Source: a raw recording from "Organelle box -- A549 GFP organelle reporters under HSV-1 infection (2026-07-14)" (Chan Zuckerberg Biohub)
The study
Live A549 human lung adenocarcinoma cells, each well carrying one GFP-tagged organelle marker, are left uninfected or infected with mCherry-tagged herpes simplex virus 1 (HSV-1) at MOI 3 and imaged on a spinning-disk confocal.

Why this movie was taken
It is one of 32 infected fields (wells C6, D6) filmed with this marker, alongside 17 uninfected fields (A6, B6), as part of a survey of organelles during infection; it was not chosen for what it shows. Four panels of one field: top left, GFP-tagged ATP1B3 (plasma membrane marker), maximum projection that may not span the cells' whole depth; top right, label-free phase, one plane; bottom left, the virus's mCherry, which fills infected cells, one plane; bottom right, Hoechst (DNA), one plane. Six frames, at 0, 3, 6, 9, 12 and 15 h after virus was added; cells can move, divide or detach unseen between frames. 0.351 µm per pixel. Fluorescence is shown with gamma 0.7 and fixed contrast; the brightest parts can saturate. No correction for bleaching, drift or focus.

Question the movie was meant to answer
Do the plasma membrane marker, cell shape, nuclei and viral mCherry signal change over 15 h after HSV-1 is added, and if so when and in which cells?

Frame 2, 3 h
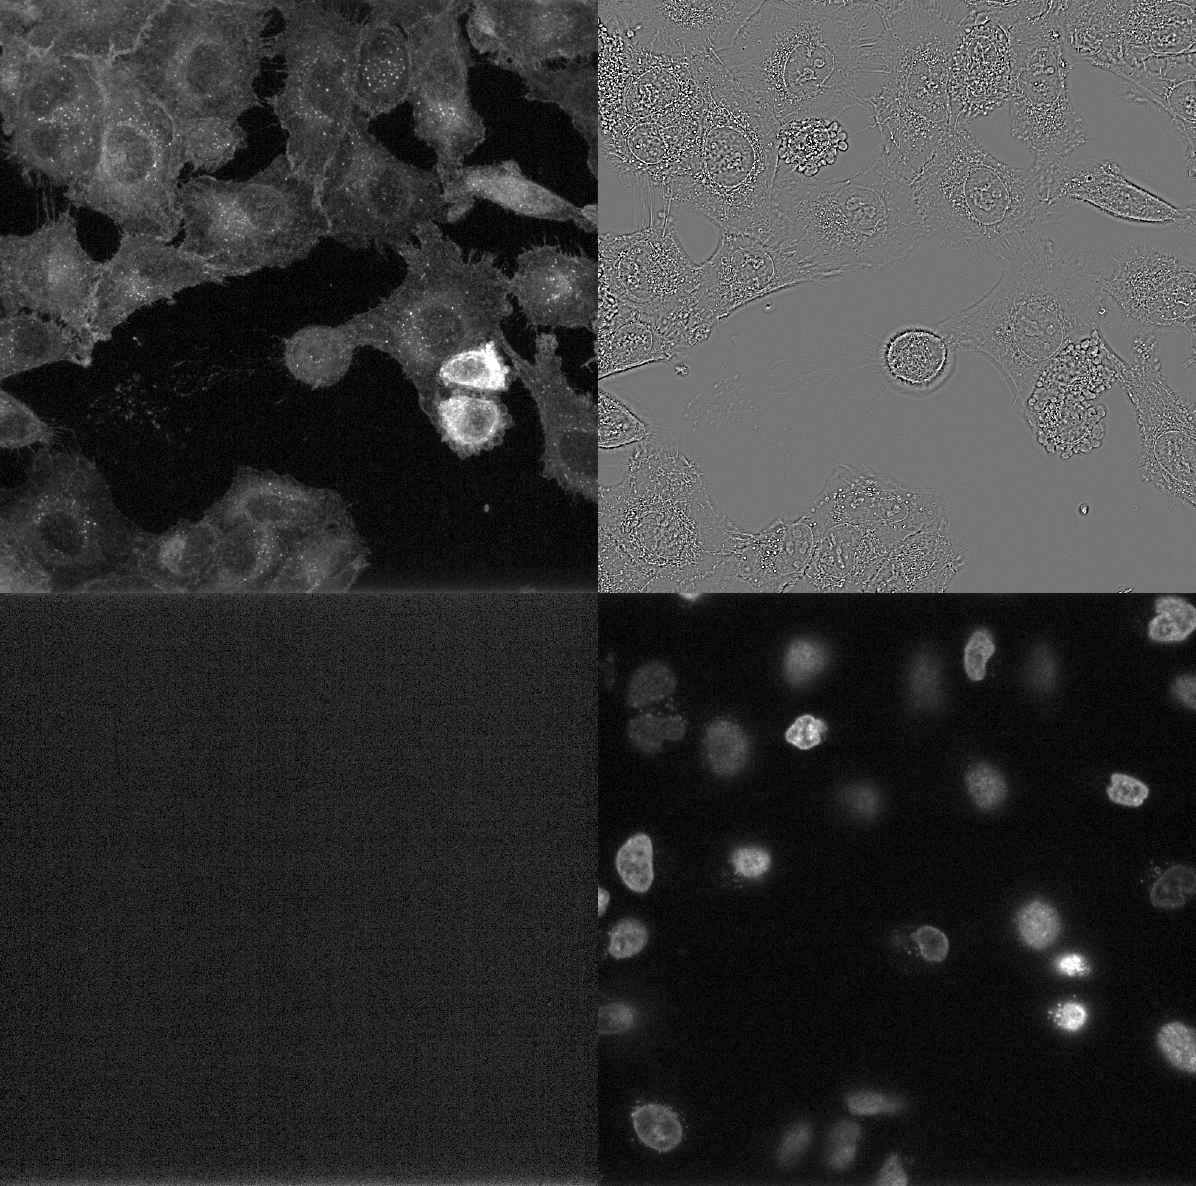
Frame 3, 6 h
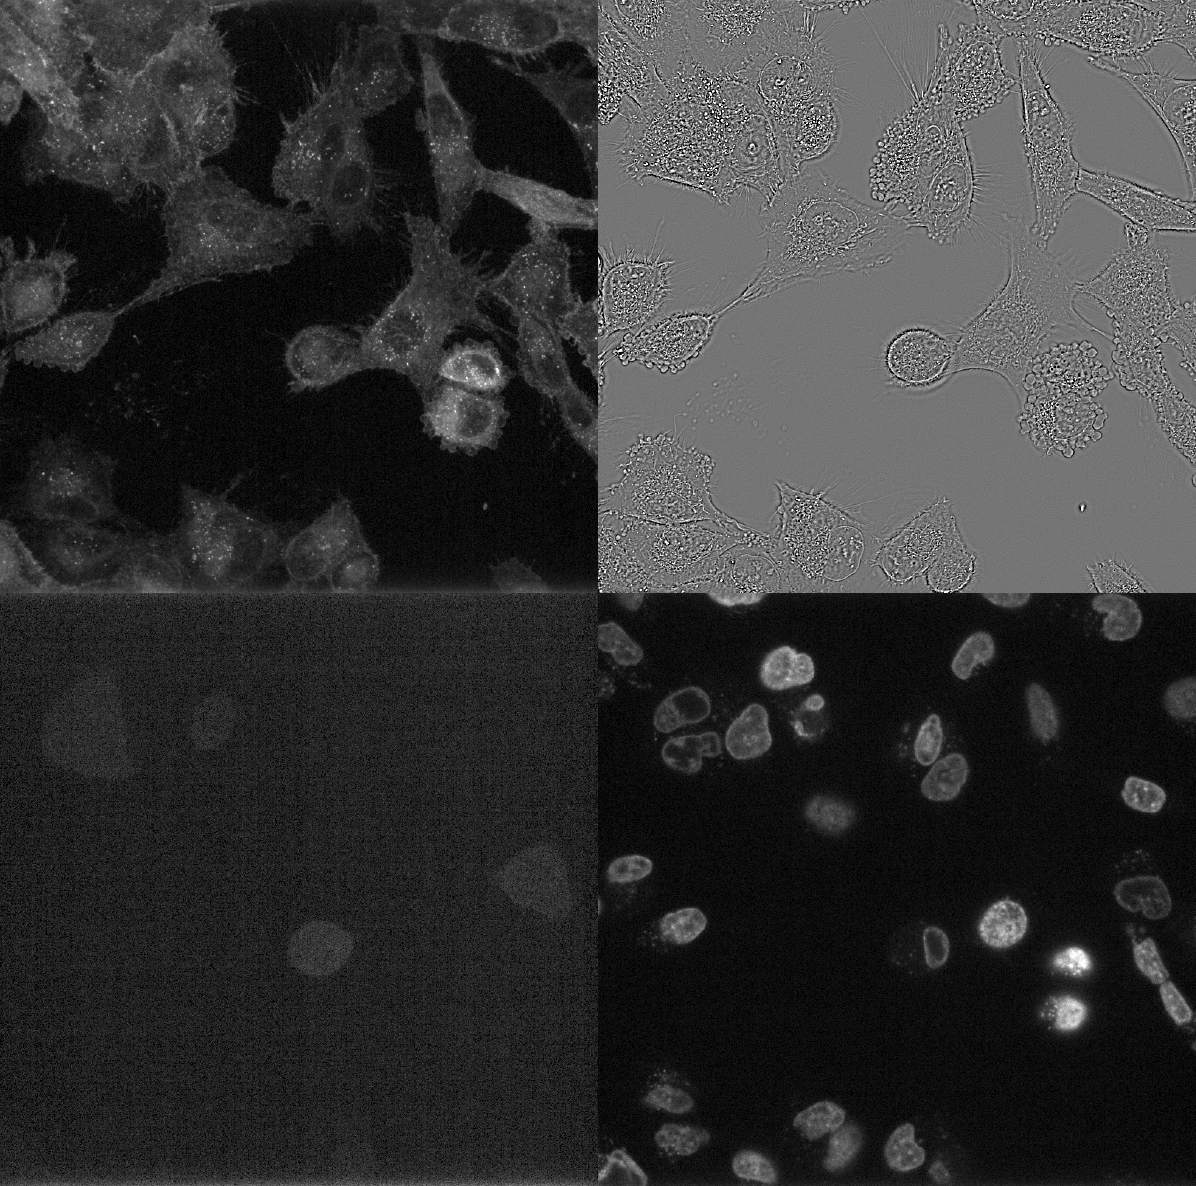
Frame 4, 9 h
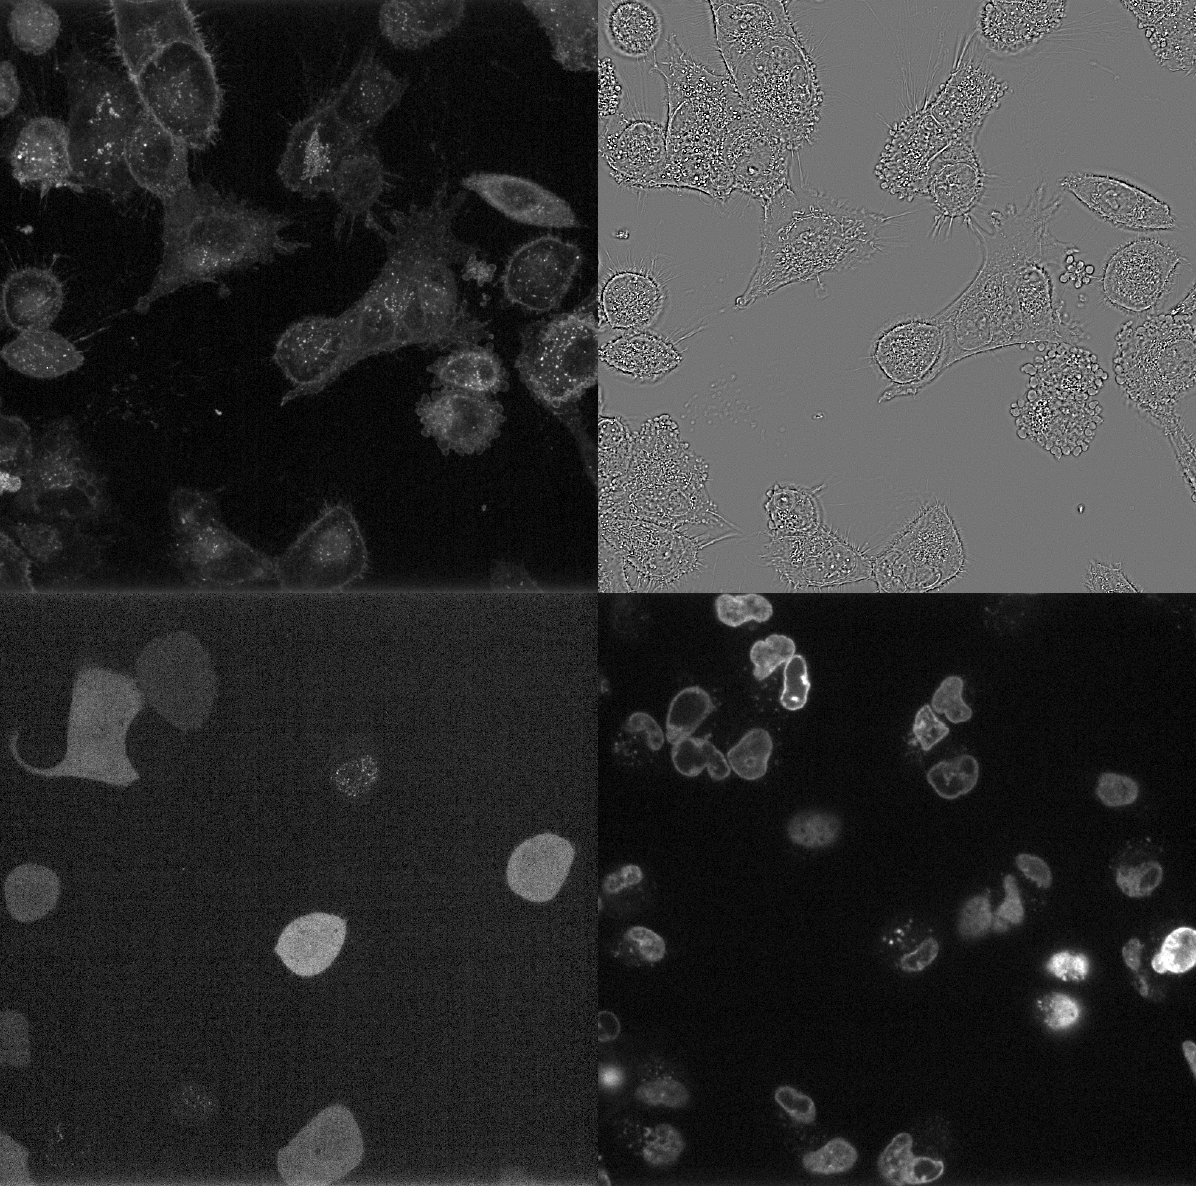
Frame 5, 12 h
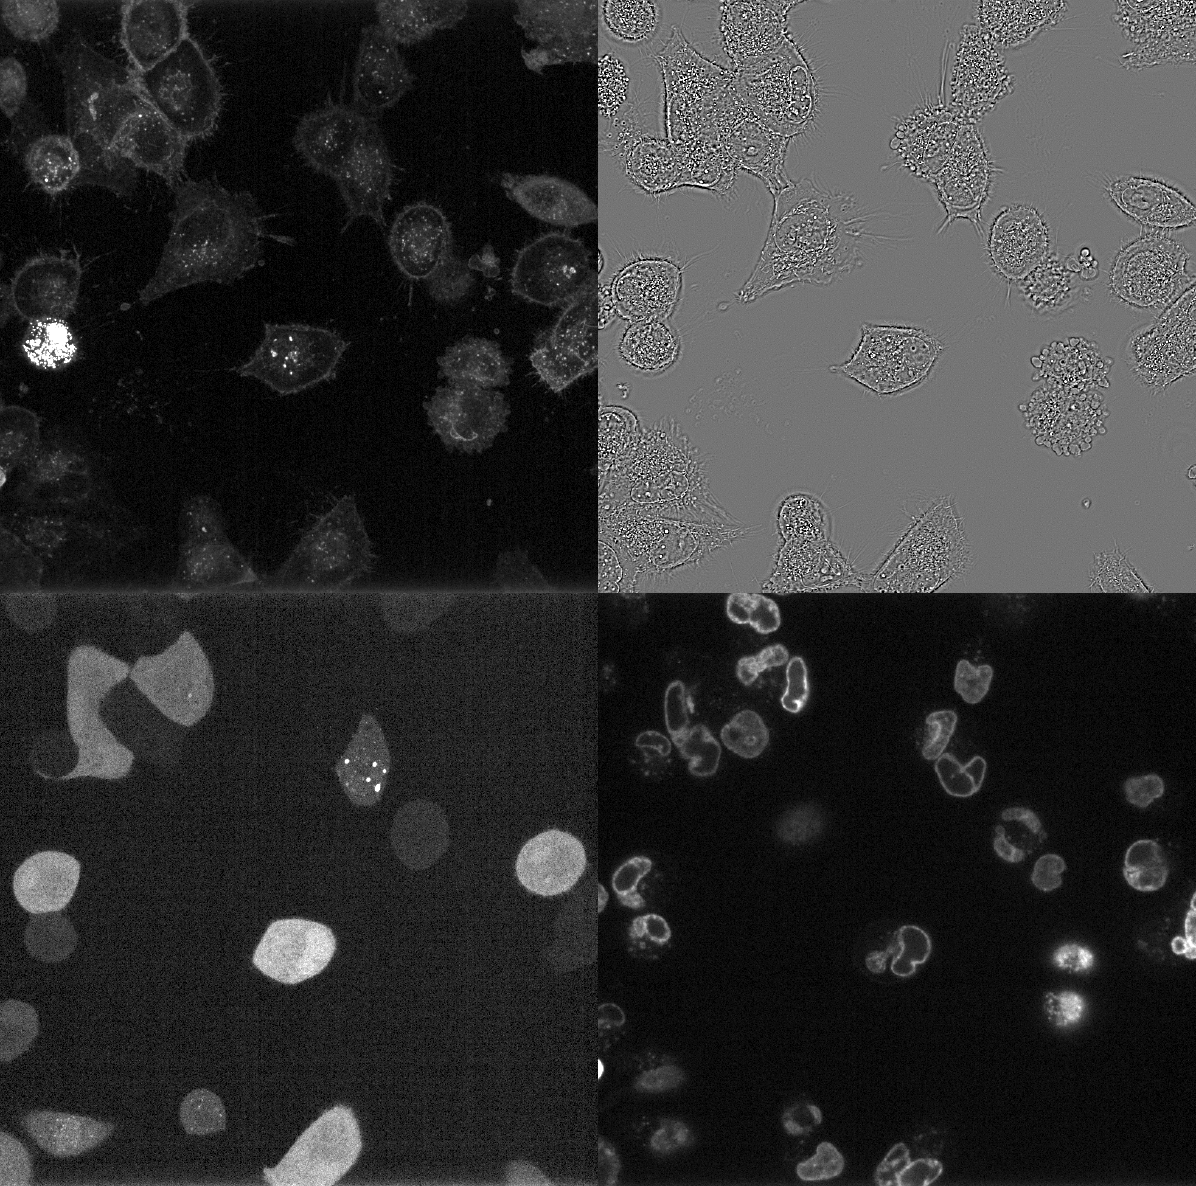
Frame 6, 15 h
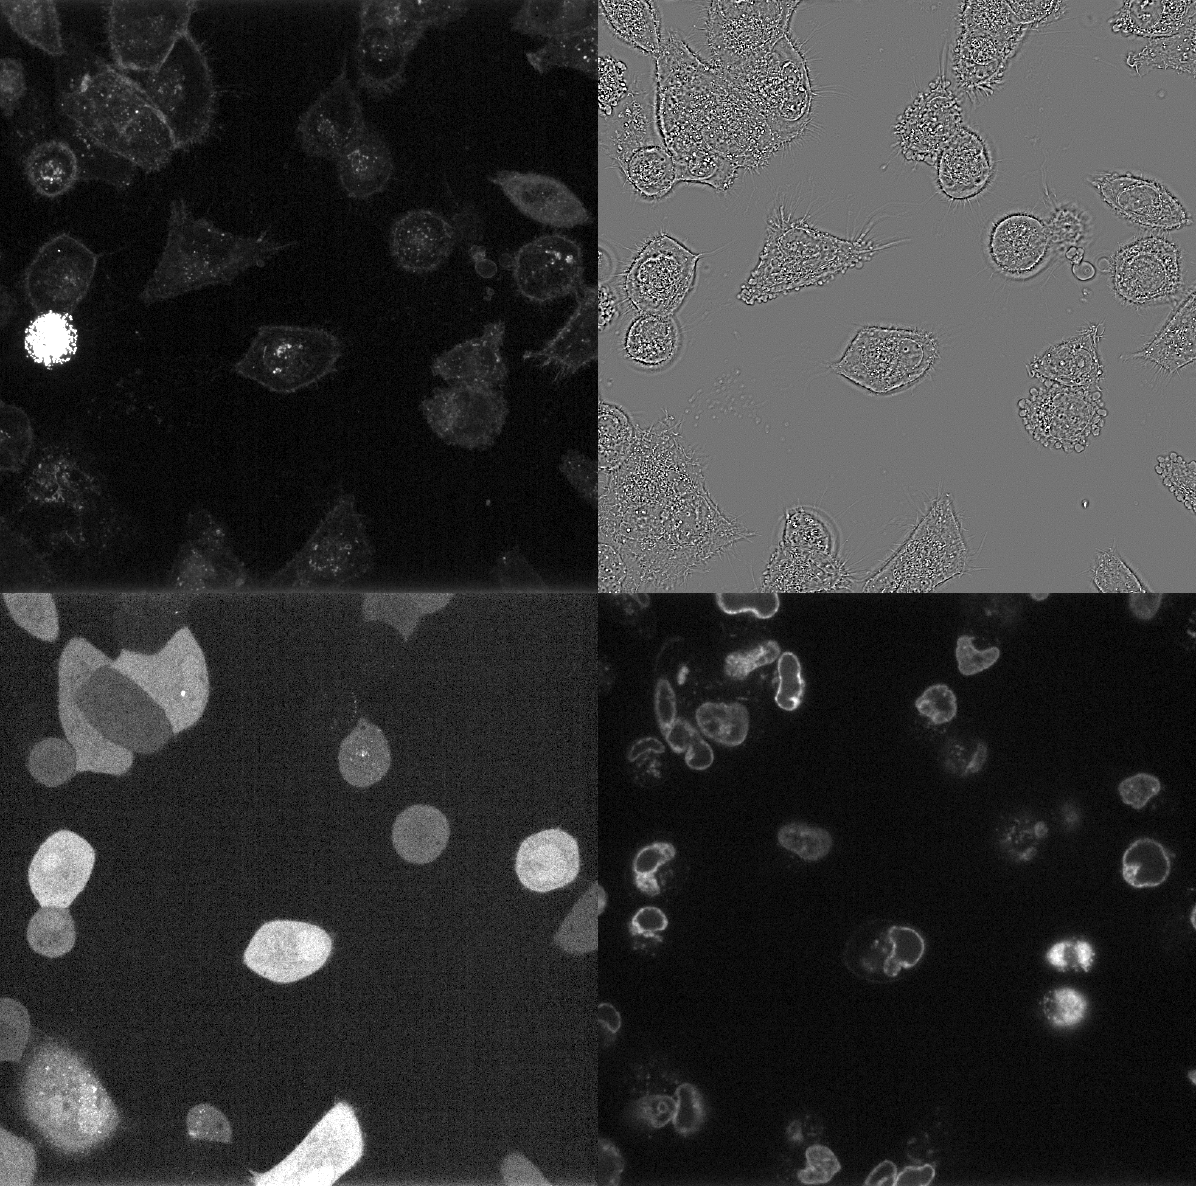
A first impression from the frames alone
One cell fills with saturating ATP1B3-channel puncta within 3 h while its more strongly infected partner does not. Seen: at 9 h the lower cell is lens-shaped, with ordinary faint ATP1B3 and no mCherry. At 12 h it is round, packed with saturating puncta, faintly mCherry-positive, and has a chromatin rim. It stays that way at 15 h, when it is clearly mCherry-positive. The partner touching it is more mCherry-positive throughout and keeps a normal thin ATP1B3 outline, and the rest of the field is dimming. Inference: ATP1B3 could be collapsing into endosomes or lysosomes, stalling in secretory carriers, or aggregating. The rise against a general fall is hard to explain by relocation of the remaining pool alone, which makes dying-cell autofluorescence or a concentrated, rounded projection serious rivals. The level of viral reporter does not predict it.

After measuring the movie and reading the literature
One infected cell abruptly fills with green granules
Between 9 and 12 hours after herpes virus was added, one of about 78 virus-positive cells in four fields filled with very bright green-channel granules and brightened further by 15 hours while its surroundings dimmed; whether the granules are the tagged membrane protein, and whether the virus caused them, is untested.

First, what is missing. No test available here can say whether the granules are ATP1B3 or whether infection caused them: there are no untagged cells, far-red channel, organelle stains, death dye or unclipped stacks. What follows is one event, 1 of 78 mCherry-positive objects at 15 h in four infected fields.

The event is real in the pixels. At 9 h the lower of two touching cells is lens-shaped, near background in mCherry, with dim ATP1B3 and a few spots. At 12 h it is round, has a chromatin rim and weak mCherry, and is packed with saturating granules. Projected signal rises at least 3.6-fold from 9 to 12 h and 5-fold by 15 h. The partner, with more mCherry throughout, does not brighten, and the rest of the field falls by about a third. At 15 h the cell's mean is 0.789; the next highest object is 0.109. Other small round cells stay dim, so rounding alone fails. None of five other movies has such a cell.

Granular green signal also occurs without infection signal: in a dead cell at 0 h with similar granule density, and, dimmer, in an uninfected cell whose spots rise from 56 to 197. So granules of this kind need no virus. This slightly favours non-reporter material (about 35%), but those cells carry the tag as well. Several measurements speak against it: mCherry in the cell triples from 12 to 15 h, so it is not plainly dying; the bright 0 h pair fades whereas this cell brightens; the Hoechst match is present at 15 h only, and in only one of two analyses.

Vesicular ATP1B3-GFP is nearly as likely (about 30%). Spots stand out more against dimming membrane in 4 of 4 infected fields and 0 of 2 controls, but absolute spot density does not rise, so this is mainly loss of diffuse label. A fragment stuck on or engulfed remains possible (about 20%).

The projection matters. A maximum projection could inflate the rise if existing label were gathered into granules, and could stack an overlying fragment; it weakens the first reader's argument against relocation. It cannot make granules in one cell alone. That viral reporter level does not predict the event rests on this single pair.

No paper accompanies the record. The nearest opened work, PMC7948757, describes late HSV-1 rounding, Golgi fragmentation and endosome dispersal. Left as new is the single-cell granule filling in the ATP1B3 channel, of unknown source.

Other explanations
1. True ATP1B3-GFP gathered in endosomes, lysosomes or stalled carriers, or unmasked there by loss of acidity, about 30%. FOR: it is the GFP channel; a few spots already at 6-9 h; spots stand out more against the dimming background in 4 of 4 infected fields (1.0-1.2 to 2.3-3.2) and 0 of 2 controls (0.8-1.1); the projection could exaggerate concentration; granules match phase texture at 12 h (r 0.102, p 0.002). AGAINST: absolute spot density does not rise in infected fields; the next cell is 7-fold dimmer at 15 h; the phase match is gone at 15 h (r -0.084). Tag side (lumen or cytosol) is unknown.
2. A bright dead fragment stuck to, engulfed by or lying over the cell, about 20%. FOR: such fragments are in this field (0 h dead cell; left edge at 9-12 h), the dead cell has similar granule density, and a maximum projection would stack it. AGAINST: granules fill the cell outline, brighten to 15 h, and the single phase and Hoechst planes show no second body.
3. Surge or aggregation of ATP1B3-GFP in this cell, about 10%. AGAINST: host shutoff in HSV-1 (established knowledge) and field-wide dimming.
4. Rounding or projection alone, under 3%: 0 of 8 other small round objects at 12 h and 0 of 13 at 15 h exceed 0.109.
5. Cell swap, mCherry bleed-through or display scaling, about 2%: the partner has more mCherry and no green gain; contrast is fixed.

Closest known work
Nearest opened: PMC7948757 (passages). HSV-1 in human fibroblasts; late in infection cells round up, the Golgi fragments and early endosomes respread; lysosomes were also followed; cells vary greatly in stage. Same: rounding, vesicle dispersal, cell-to-cell variation. Differs, and left as new: one cell's ATP1B3-channel signal rising at least 3.6-fold in 3 h as granules; no ATP1B3, no A549.
PMC7539533 (passages): HSV-1 removes selected surface proteins through pUL56/GOPC. Bulk proteomics in HaCaT; ATP1B3 not matched in the searched text (supplementary tables not seen); no granules.
PMC3838283 (passages): HSV-1 gM removes tetherin from the plasma membrane. Different protein, no granule-filled cell.
PMC10374626 (passages): single-cell heterogeneity in HSV-1, including A549; no Na,K-ATPase match.
PMC7273502 (opened): HSV-1/VZV proteomes; no match for ATP1B3.
PMC8283768 (not opened, abstract): Na,K-ATPase beta subunit ubiquitination and endocytosis in alveolar cells under hypercapnia; different trigger.
PMC8973892 (not opened, abstract): autofluorescent granules confound fluorescence work in microglia.

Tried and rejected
Cross-channel matching of granules is inconsistent between boxes and frames and cannot name the source. The A6_2 granular cell, tried as a positive control for Hoechst matching, beat its shift null at only 3 of 5 frames, weakly. Hoechst on versus off clipped pixels outside the nucleus (37.0 v 33.6; 35.5 v 23.7) is confounded by nearness to the nucleus. Relative spot contrast as evidence of internalisation is confounded by the falling background. mCherry-GFP anticorrelation (rho -0.43, -0.42, -0.24 at 9, 12, 15 h) pools wells and possibly overlapping fields; not used. It does mean viral reporter level is weakly related to green signal in general. A last literature search was refused at the limit.

